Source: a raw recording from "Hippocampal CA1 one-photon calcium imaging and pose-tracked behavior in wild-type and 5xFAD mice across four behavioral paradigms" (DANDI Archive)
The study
The collection holds 201 sessions from 47 mice, wild-type and 5xFAD (an amyloid model of Alzheimer's disease), in three open-field paradigms and a contextual fear task; some mice received saline or MK-801. It was made for asking how CA1 cells represent place, movement, objects and context across days, genotypes and treatments.

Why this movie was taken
It is one routine recording, not chosen for its content. A wild-type female (H39, 8 months) moves freely in a 44 x 44 cm arena with four fixed objects, day 4 of 4. GCaMP6s brightens as calcium rises in active neurons. Left: fluorescence, fixed contrast. Right: local dF/F above each pixel's 30th percentile, diffuse background removed, black 0 to white +43.6%; field-wide changes show only on the left. The clip lasts 59.43 s (178 frames, about 0.34 s apart, each averaging 10 raw frames), from 421 s into the session; 2.53 µm per pixel; motion-corrected; lossy compression. Speed is 0-1 cm/s throughout, always in the centre zone. Scored: at object 3, 0-43.1 s; rearing (automatic) in bouts between 22.0 and 44.8 s; motionless bouts, the longest 31.6-41.0 s.

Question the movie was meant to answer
Which CA1 cells show calcium changes, when, and does their activity relate to the scored behaviour?

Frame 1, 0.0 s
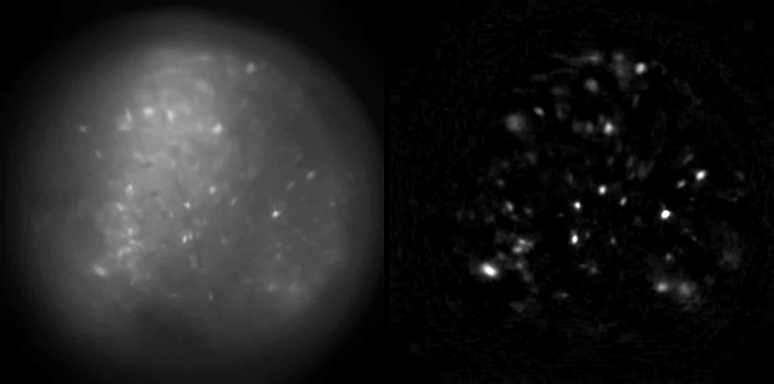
The movie looks down on hippocampal CA1 in an awake wild-type mouse, where excitatory pyramidal cells form a thin sheet among fewer inhibitory interneurons. When a CA1 cell fires, especially in a burst, voltage-gated channels and NMDA receptors let calcium in; GCaMP6s binds it and brightens within a few hundred milliseconds, then fades over a second or more as calcium is pumped out and the sensor lets go. In other work, each CA1 cell fires at few places, so only a minority is active at once. During stillness, place coding gives way in part to sharp-wave ripples, brief synchronous bursts that can replay earlier paths. This mouse is nearly stationary at a familiar object, so the recording can ask whether cells fire steadily for that spot, in scattered transients, or together, and whether rearing or immobility changes this.

At the start, activity is already sparse and distributed: about half a dozen compact, soma-sized cells stand well above their own baselines, separated by many quiet or weakly active ones. Their calcium rose before the clip, so onset and order are unknown. Broader, dim patches are probably deeper, out-of-focus cells or neuropil. One frame cannot show whether the bright cells fired together or are fading from separate events.

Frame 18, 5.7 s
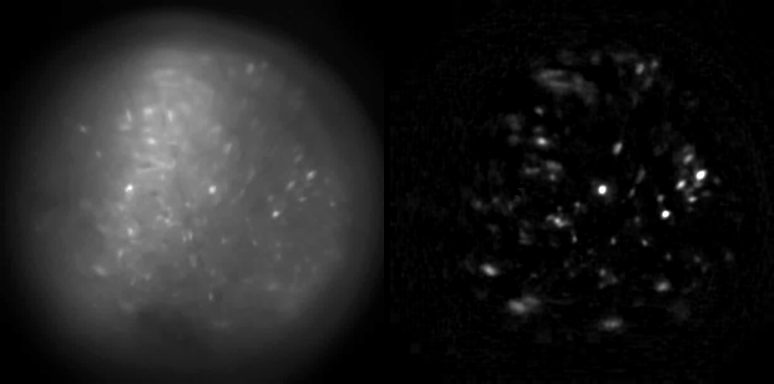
CA1 is passing activity among different small sets of cells while the mouse stays at object 3, so this looks more like staggered transients than one fixed ensemble. Two neighbouring central cells and the bright cell at the lower left fade over several seconds, as expected when firing slows or stops and calcium is cleared. Others have switched on meanwhile: two elongated cells brighten by 1.0 s and a further handful by 2.0 s, then most decline. By 5.7 s a central cell that had been dimming jumps to strong fluorescence within about a second, probably a fresh burst, and several neighbours at the far side of the field rise too.

One cell stays bright throughout, which suggests repeated firing; it could be coding the place or object, or could simply be more excitable. Grouped rises might reflect sharp-wave ripples, but these frames are too slow to show that. Because the turnover precedes any scored rearing, rearing is not needed to explain it.

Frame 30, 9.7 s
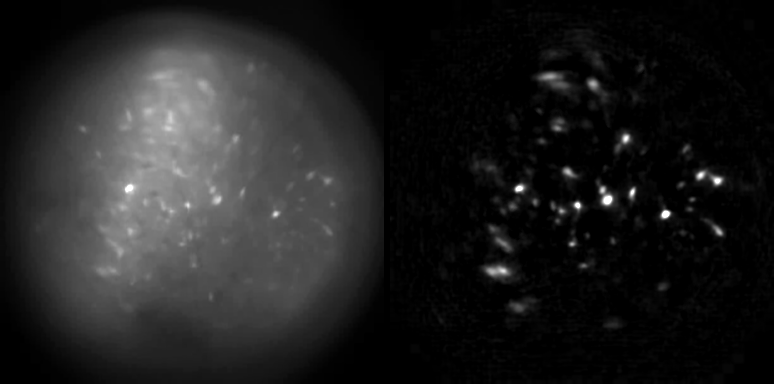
CA1 shifts from one-at-a-time transients to a more coordinated recruitment. Through 9.1 s, cells take turns: the central cell that burst at 5.7 s fades over about three seconds, a cell below it peaks near 7.1 s and declines, and one on the left switches on by 7.7 s and stays bright. Then, between 9.1 and 9.7 s, about ten well-separated cells rise together, more than independent firing at their usual rates would be expected to align. One is right beside the fading central cell, so neighbours can fire independently.

The persistently bright cell noted earlier dims until 9.1 s and rebounds with this group, favouring repeated bursts over steady firing. The mouse has been scored motionless since 8.6 s, so a sharp-wave ripple driven from CA3 is possible. In other work, however, only about one in eight synchronous CA1 calcium events coincided with a ripple [PMC6435325], and synchronous firing locked to theta also occurs in still mice [PMC12517686]. A focus shift is a poor explanation, since field-wide fluorescence hardly changes and the left cell keeps its gradual decline. No rearing is scored yet, and position hardly changes, so place alone does not explain the switch.

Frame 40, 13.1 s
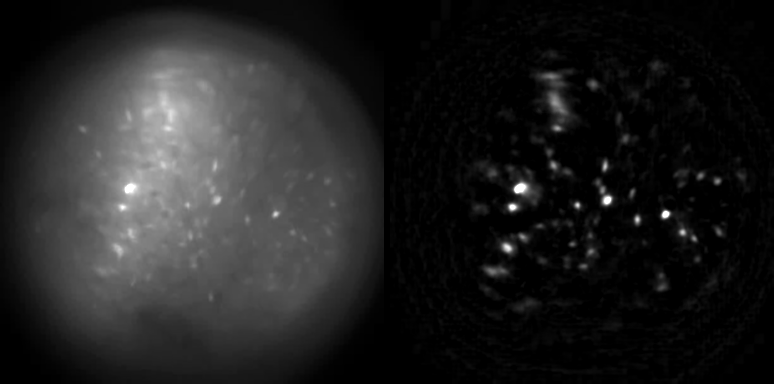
CA1 replaces much of the group recruited at 9.7 s with a second set, and this handover is itself staggered. The large central cell peaks near 10.4 s and dims slowly, while the cells above it and at the far right fade over two to three seconds, consistent with calcium clearance after a brief burst.

As they decline, a cell beside the bright left one switches on by 11.4 s. By 12.1 s the left cell, which had been fading, fires up again, joined by small cells near the centre; a lower-left cell follows by 13.1 s. The left cell's rebound on incomplete decay points to a renewed burst.

Diffuse fluorescence also starts to rise, most visibly along the left and upper tissue, with a broad patch at the top; by 13.1 s the whole field is about 6% brighter than at 12.1 s. Shared input to neuropil and out-of-focus cells could do this, as could blood volume or slight tissue movement, though none of these easily gives the opposite changes in sharp cells. The mouse is still at object 3 and not rearing, but a motionless bout scored from 8.6 s ends at 12.8 s. Most of the turnover happened while it was still, so movement is not needed for it; small movements may have contributed to the diffuse rise.

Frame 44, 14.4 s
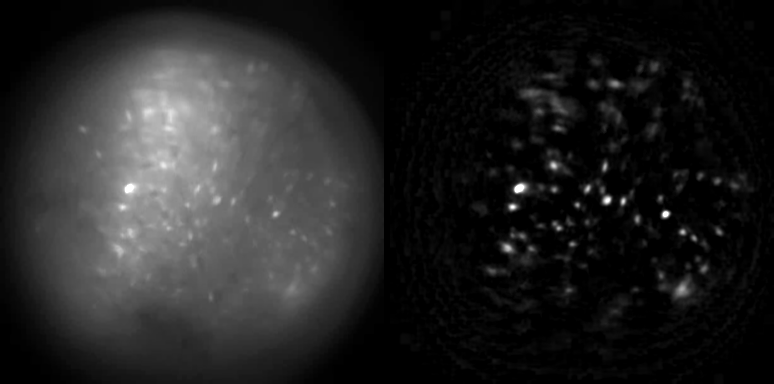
CA1 tissue brightens as a whole while a few small cells switch on in quick succession. Across the field, fluorescence has risen about 13% since 12.1 s, in the second and a half after a motionless bout ended at 12.8 s. The set of clearly active cells does not grow, because about as many fade as join; the broadening comes from weak and diffuse signals. A cluster between the lower-left cell and the centre switches on by 13.4 s, peaks near 13.8 s and is already dimming by 14.4 s. The cell just right of the bright central one rises over the same frames, and one to its upper left follows at 14.1 s. The lower-left cell and the smaller left cell fade gradually, as calcium is cleared.

In other work, a single sharp-wave ripple lasts roughly a tenth of a second. Onsets spread over about 0.7 s therefore fit several ripples or separate inputs better than one shared volley, although differences in burst size and sensor rise time could add some stagger.

A diffuse patch grows at the lower right and others spread across the upper tissue. Shared input to neuropil and deeper cells could brighten the whole field, but so could blood volume, focus or tissue movement as the mouse stirs. No rearing is scored, and speed stays near zero.

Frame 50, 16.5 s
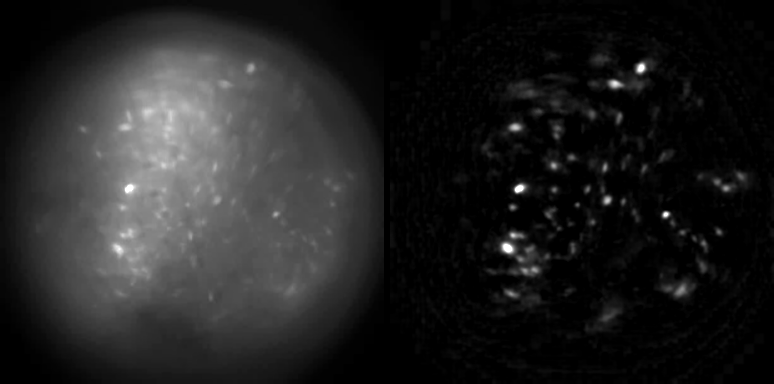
CA1 hands activity from the central cells to others scattered toward the edges of the field, again one after another. A cell at the upper edge switches on by 15.1 s and stays strong from 15.4 s, beside an elongated neighbour that was already active. A cell on the upper left then climbs from about 15.4 s to 16.1 s. The lower-left cell, which had been dimming, fires up again at 16.1 s and is brighter still at 16.5 s; this jump on an incomplete decay points to a new burst, with small cells just below it joining in.

Meanwhile the large central cell and the smaller left cell fade gradually, as calcium is cleared. Field-wide fluorescence peaks near 15.0 s, almost a fifth above its level at 12.1 s, then loses more than half of that rise by 16.5 s, and the diffuse upper and lower-right patches weaken with it. The number of clearly active cells stays about the same, so the field-wide swing is not a simple readout of how many cells fire.

In other work, neighbouring CA1 cells show no shared map of place or objects [PMC12933062], so the lower-left grouping may reflect shared local input or chance. With the mouse still at object 3 and not rearing, internal drive is plausible but unproven; unscored head movement could also contribute.

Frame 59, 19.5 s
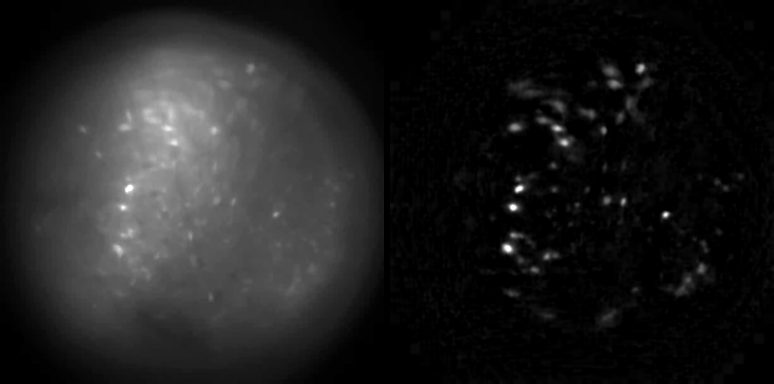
CA1 activity moves from the lower left into the upper tissue, where neighbouring cells are recruited step by step. Small cells below the bright lower-left cell peak near 16.8 s and then fade, while a broad upper patch brightens. By 17.5 s two touching upper cells and another to their right have switched on. The small cell below the bright left one, probably the one that faded earlier, rises again by 17.5 s and is strong from 18.1 s, as expected of a renewed burst. A cell right of the dimming large central cell peaks around 18.5-18.8 s and is weaker by 19.5 s, when one more cell lights up just below the upper pair.

The lower-left cell still looks maximal in dF/F, but its raw fluorescence falls, so display saturation hides a decline: calcium is clearing rather than being held up by steady firing. The new curved, diffuse patches at the upper right could be neuropil or slight tissue movement. With no rearing yet and the position unchanged, these staggered onsets again fit separate inputs or successive ripples better than one volley.

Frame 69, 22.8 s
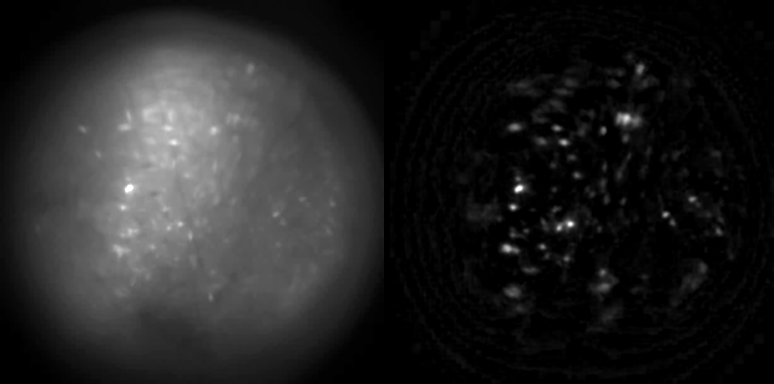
CA1 goes from a quiet stretch of mostly decaying transients to a new recruitment, close to the first scored rearing at 22.0 s. Until 21.8 s the two touching upper cells, the lower-left cell and the right-hand cell dim gradually as calcium is cleared, with few additions: a neighbour joins the lower-left cell by 20.1 s, and a small pair to its right appears by 21.2 s. Field-wide fluorescence starts to climb at 21.8 s, just before the scored onset, and is about 13% higher by 22.8 s.

After rearing begins, a cluster right of the upper cells emerges faintly at 22.2 s and is strong by 22.8 s. That small pair brightens sharply, the persistent left cell rebounds, and weak cells appear across the centre and right. So far these gains only balance the losses among clearly active cells.

Rearing is a time of attentive sampling in which rats need dorsal hippocampal activity for later spatial memory [PMC10105745], and it could add visual and arousal-related input. The pair's earlier onset and the early field-wide rise show that not all of this began with it. Tissue movement is also a serious alternative, because the upper tissue blurs as faint patches appear; it less easily explains the strong rises alongside continued fading of the lower-left cell. One bout cannot establish rearing-related coding.

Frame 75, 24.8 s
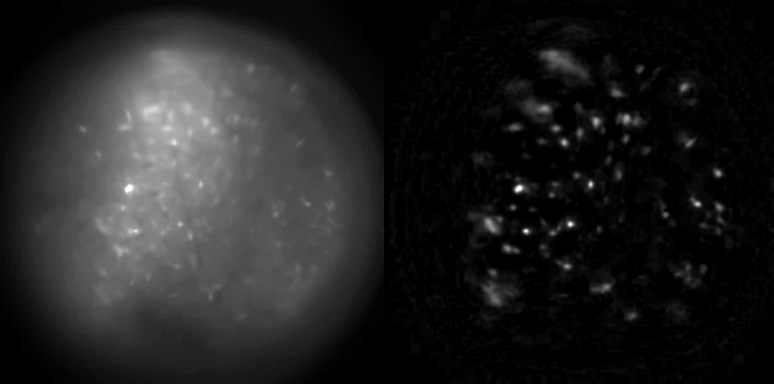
CA1 reaches a broad recruitment by 23.5 s, when the number of clearly active cells has nearly doubled within two-thirds of a second. About ten scattered cells rise almost together between 22.5 and 23.5 s, at the upper limit of what independent firing would align; later additions are staggered. Two cells toward the right edge strengthen by 23.5 s, when a compact cell to the left of the small central pair switches on sharply. A central cell follows at 24.2 s and peaks near 24.5 s, and another beside the upper-right cluster is clear by 24.8 s. Meanwhile the cell below the persistent left one dims, and the pair's left member weakens while its partner stays bright, consistent with separate bursts and calcium clearance.

The mouse is scored both rearing and, from 22.7 s, motionless, so it may be holding a raised posture while it samples its surroundings. Continuing gross movement is therefore a less likely cause of the new cells than the posture change itself.

Broad patches emerge at the left and lower-left margins by 23.5 s, as field-wide fluorescence peaks, and one at the top grows to 24.8 s. Common input to neuropil or deeper cells could do this, but a posture-related tissue shift is equally plausible. The compact cells' onsets are harder to explain that way; they show continued activity, though not that it encodes rearing.

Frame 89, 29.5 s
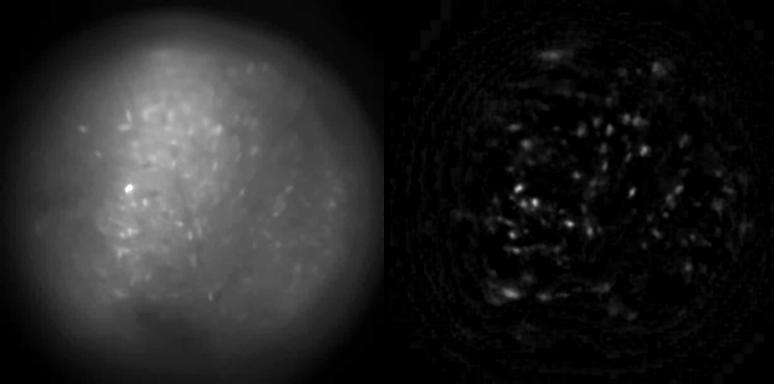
CA1 keeps passing activity between cells, but later recruits only partly offset the decay, so the broad response that followed the first rearing onset subsides by 29.5 s. Clearly active cells fall to about a third of their number at 24.8 s, and more than half of that loss comes before the rearing bout ends at 28.0 s, so rearing did not sustain them. A cell right of the upper cluster brightens by 25.5 s, dims through 27.2 s, then jumps higher at 27.9 s before fading again. This rebound indicates two bursts with partial calcium clearance between them. An elongated cell right of centre appears by 26.5 s and peaks near 27.2-27.9 s. A cell just below the persistent left one, possibly the one active earlier, switches on sharply at 27.9 s, while the persistent cell and the central pair's right member decline.

Several streak-like cells on the right emerge together by 26.5 s as edge cells weaken. This could be shared input, but a small focal or lateral tissue shift is an equally good explanation. The broad left and upper patches also wane, although field-wide fluorescence stays raised. The mouse remains at object 3, so the separately timed bursts show turnover without a change of place. A second rearing bout is scored from 29.3 s, with no recruitment yet.

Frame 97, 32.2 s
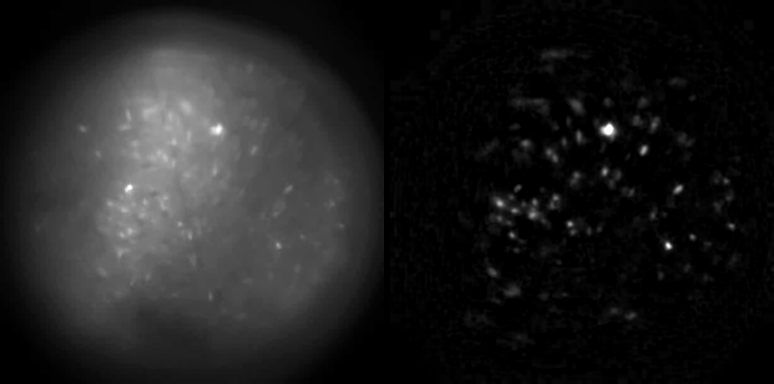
CA1 shifts from subsiding activity to a second grouped recruitment, smaller than the one near 23 s but with one much stronger cell. It comes within about a second of the second rearing bout, scored from 29.3 s, and about a second before the longest motionless bout starts at 31.6 s. A cell in the upper centre rises slightly at 29.9 s and is very bright by 30.6 s, standing out in raw fluorescence too, which points to a strong burst. Over that same step, a cell to its right brightens and a distant one at the lower right switches on. A cluster beside the persistent left cell follows by 30.9 s, and a small cell below the large one peaks near 31.2 s.

A shared volley, perhaps ripple-related, could explain the near-simultaneous first rises, but the later onsets suggest further input. A new upright posture could also bring fresh sensory input or arousal, as after the first rearing onset. Small tissue movement may add to the weaker cells, since the elongated cell right of centre disappears quickly.

Once the mouse is motionless, with rearing still scored, most cells fade slowly through 32.2 s as calcium clears, although the large cell barely declines. Immobility therefore did not trigger this recruitment; the posture change might have.

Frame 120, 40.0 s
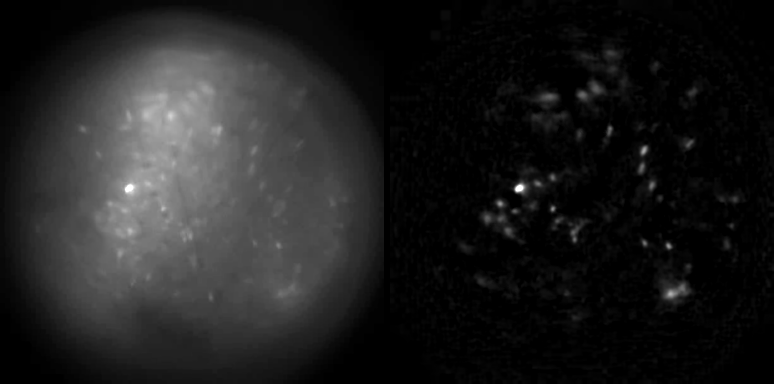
CA1 becomes sparser once the mouse is motionless, but it does not fall silent: small sets of cells keep bursting in turn, then a wider group is active by 40.0 s. The low point is near 35.6 s, with about three clearly active cells, the fewest so far. The large upper-central cell takes about 4.4 s to halve, slower than most transients here (about 2.4-4 s), so some firing probably continued during the decay. Most weaker members of the earlier group are gone by 34.6 s, when a small lower-central pair is on. A cluster on the left fires again by 35.3 s, two separated cells to the right of the large cell are strong by 36.3 s, the lower-right cell rebounds by 37.3 s, and its neighbour joins by 38.6 s.

At 39.3 s the left cell that had been bright from 7.4 s to about 31 s fires again and is saturated by 40.0 s, in raw fluorescence too, pointing to a strong burst. Nearby cells and a diffuse lower-right patch rise with it. Shared input, such as ripples during stillness, is possible, but the blurred upper patches and branching outlines suggest some tissue shift.

The automatic score gives rearing for most of this motionless bout, so the mouse may be holding an upright posture at the object, or the label may be wrong. Either way, locomotion cannot explain the turnover.

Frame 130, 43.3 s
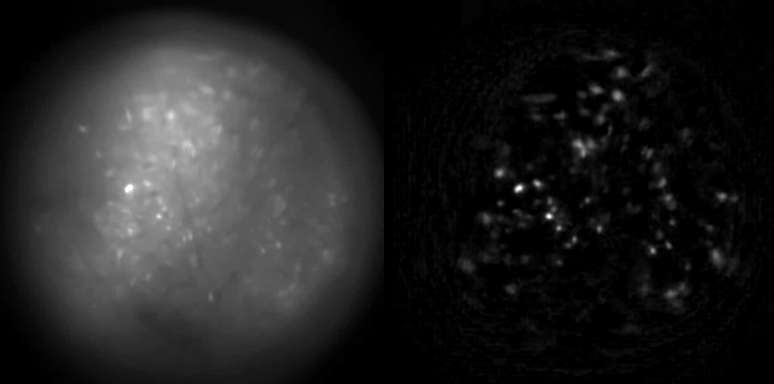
CA1 exchanges members of its active set across the end of the longest motionless bout at 41.0 s without a jump in its size. The widening came earlier, between 39 and 40.3 s, while the mouse was still immobile; clearly active cells then stay level and creep up only by 43.3 s. While the mouse is still immobile, a cell within the branching outlines becomes compact and bright by 40.6 s, so real firing probably contributed there, and an elongated cell to its right joins it. After 41.0 s, weak cells appear across the centre and right by 41.6 s as the earlier right-hand pair fades. A short chain between the left cell and the centre is strong by 42.3 s, its brightest member clear in raw fluorescence too. An upper cell follows by 42.6 s and an upper-central cluster by 43.3 s, while the left cell declines slowly as calcium clears.

Rearing is again scored from 40.8 s. Renewed movement could bring sensory or arousal-related input and perhaps the slow rise in field-wide fluorescence, but it could also shift the tissue, a strong alternative for the many faint spots. The chain's sharp rise beside cells that stay in place better supports bursting. Object 3 scoring ends at 43.1 s, too late to explain most of these onsets.

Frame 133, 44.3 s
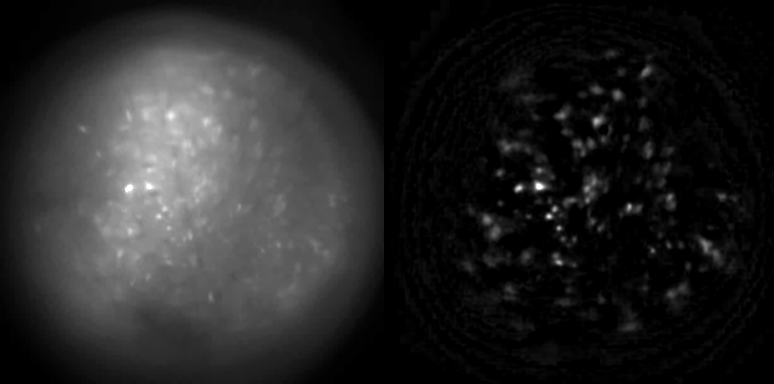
CA1 tissue brightens across the whole field in the second after object 3 scoring ends at 43.1 s, by about 9%, and weak signals spread while the number of strongly active cells stays level. Some cells build activity while others only decay. The cell just right of the bright left one climbs from weak at 43.3 s to the strongest in dF/F by 44.0-44.3 s and brightens in raw fluorescence too. Several frames of rise suggest sustained or repeated firing rather than one brief burst. An upper-central cell, a pair right of centre and a small cell below the chain all step up by 43.6 s, while the chain's brightest member and the upper-central cluster fade as calcium clears.

A central patch with fine structure grows through 44.3 s. Shared input to cells and neuropil could do this and brighten the field, but so could blood volume or a focus shift as posture changes: one rearing bout ends at 43.8 s and another is scored from 44.1 s. Because speed stays near zero, altered head direction or attention is a plausible driver, but the field-wide rise had begun before 43.1 s.

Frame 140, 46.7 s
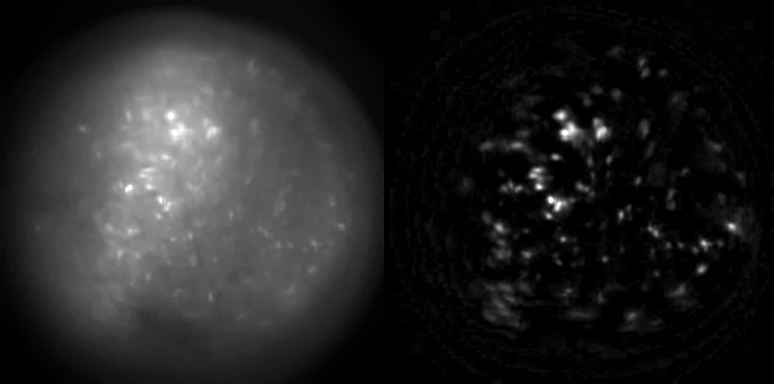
CA1 recruits a large group around the end of the last rearing bout at 44.8 s, and its strongest signals then gather into a few local clusters. About ten cells rise almost together between 44.0 and 45.0 s, at the upper limit of what independent firing would align, as field-wide fluorescence peaks, and clearly active cells grow from about 15 to 24 by 45.7 s. The upper cell and a neighbour below it both climb steeply from 44.7 s and are strong by 45.0 s. The neighbour stays bright, suggesting continued firing, and by 46.7 s an adjoining cell and another to its right have joined, all clear in raw fluorescence too. The cell beside the bright left one dims slowly after 45.0 s while cells just above it rise, and part of the chain below becomes a bright, compact group between 45.7 and 46.7 s. The pair right of centre peaks at 45.0 s and then decays as calcium clears.

One shared drive could have started the first rises, but the later cluster members need successive or local inputs. The fine-structured central patch fades as rearing ends, so posture-related tissue shift may have contributed to it. The row of small cells on the right and the streaked lower-left patch, which strengthen by 46.0 s, could also be partly movement. The clusters keep building after rearing stops and while the mouse is scored motionless from 45.3 s, so neither ongoing rearing nor movement is needed to sustain them.

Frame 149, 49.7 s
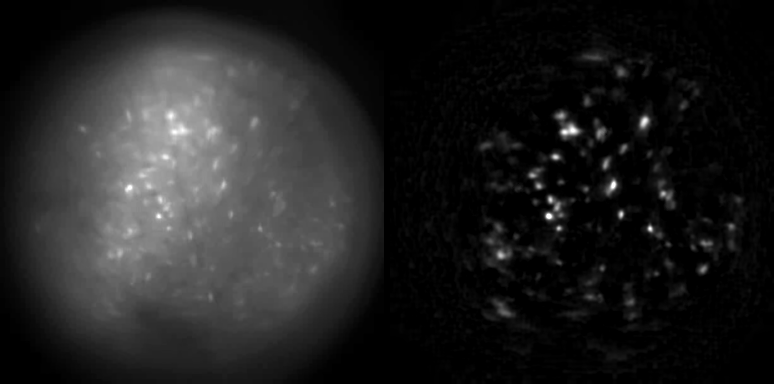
CA1 hands activity from the left and upper clusters to separate cells in the centre and right, so the concentration seen at 46.7 s does not last. The upper pair's right-hand neighbour and the chain's compact group dim gradually as firing slows and calcium clears. One cell between these clusters still switches on by 47.0 s, stays strong for about two seconds and then fades. The lowest cell of the chain group brightens by 48.7 s while its neighbours decline, showing that its members can fire independently.

Right of centre, one cell becomes strong at 48.7 s. A cell above it and another to its lower right follow at 49.0 s, and a more distant upper-right cell rises sharply by 49.7 s. The upper two stand out in raw fluorescence too, supporting real bursts.

These steps fit successive inputs or ripples better than one volley. The streak at the top edge may be tissue shift. Rearing and object 3 scoring have both ended and speed is near zero, so neither is needed for this turnover.

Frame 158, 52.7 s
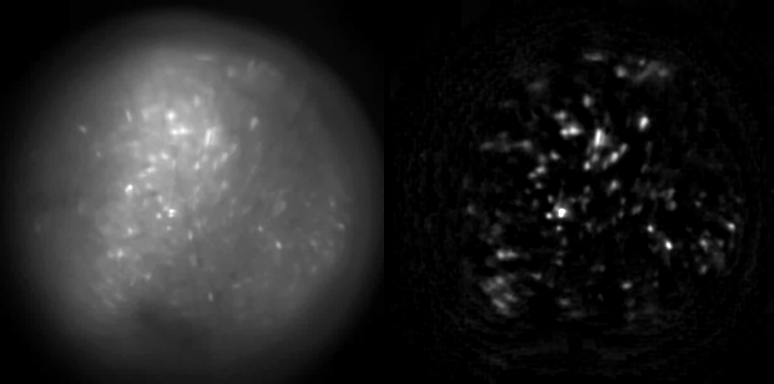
CA1 moves from decay of the right-of-centre cells to new local recruitment, fastest in the last second. The upper-right cell peaks near 50.4 s and then dims slowly, while the strong cell below it fades earlier as calcium clears. By 50.4 s a neighbour right of the lowest chain cell has switched on, and a cell toward the right edge peaks near 50.7 s and is weak by 51.7 s.

A cell beside the upper pair then rises by 51.7 s. By 52.7 s the chain neighbour, which had been fading, jumps to its brightest, pointing to a second burst, and a separate small cell at the lower right lights up within the same step. That near-coincidence could reflect shared drive, perhaps a ripple.

The upper cell stretches into a streak and an arc of spots forms beside it, with raw fluorescence rising around them. Active processes or neighbouring cells could contribute, but a tissue shift is equally plausible, as for the lower-left patch that spreads from 51.0 s. No scored rearing or object visit accompanies these changes.

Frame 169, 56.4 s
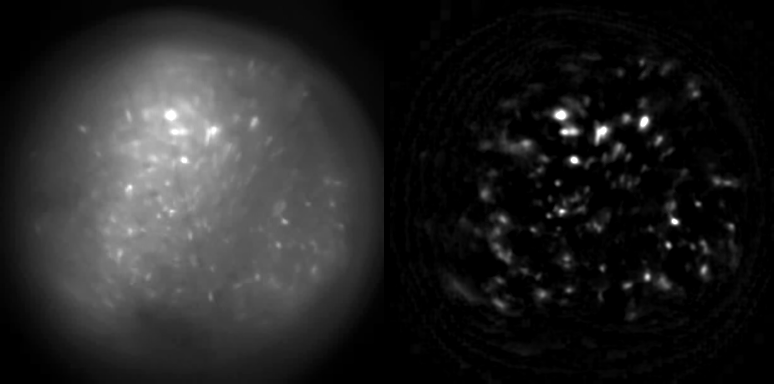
CA1 recruits cells in two waves, about two seconds apart, while the lower chain cell that burst at 52.7 s slowly dims as calcium clears. In the first, by 54.1 s, two small central cells above it and a cell at the right edge switch on. An elongated group right of the streaked upper cell peaks at 54.1-54.4 s, then fades.

Between 55.7 and 56.4 s, several separated cells rise together. The upper-left cell, already active since 53.4 s, becomes the brightest in raw fluorescence. The upper-right cell and one of the small central cells rebound after partial decay, which points to new bursts, and a right-hand cell switches on as its lower neighbour weakens. Shared drive, perhaps a ripple, is plausible, but sampling cannot exclude separate inputs.

The streaked cell gains a compact bright end, so an adjoining cell probably fired, although tissue shift may contribute. The diffuse lower-left crescent could be neuropil or shift. Both waves come without scored rearing, object contact or locomotion.

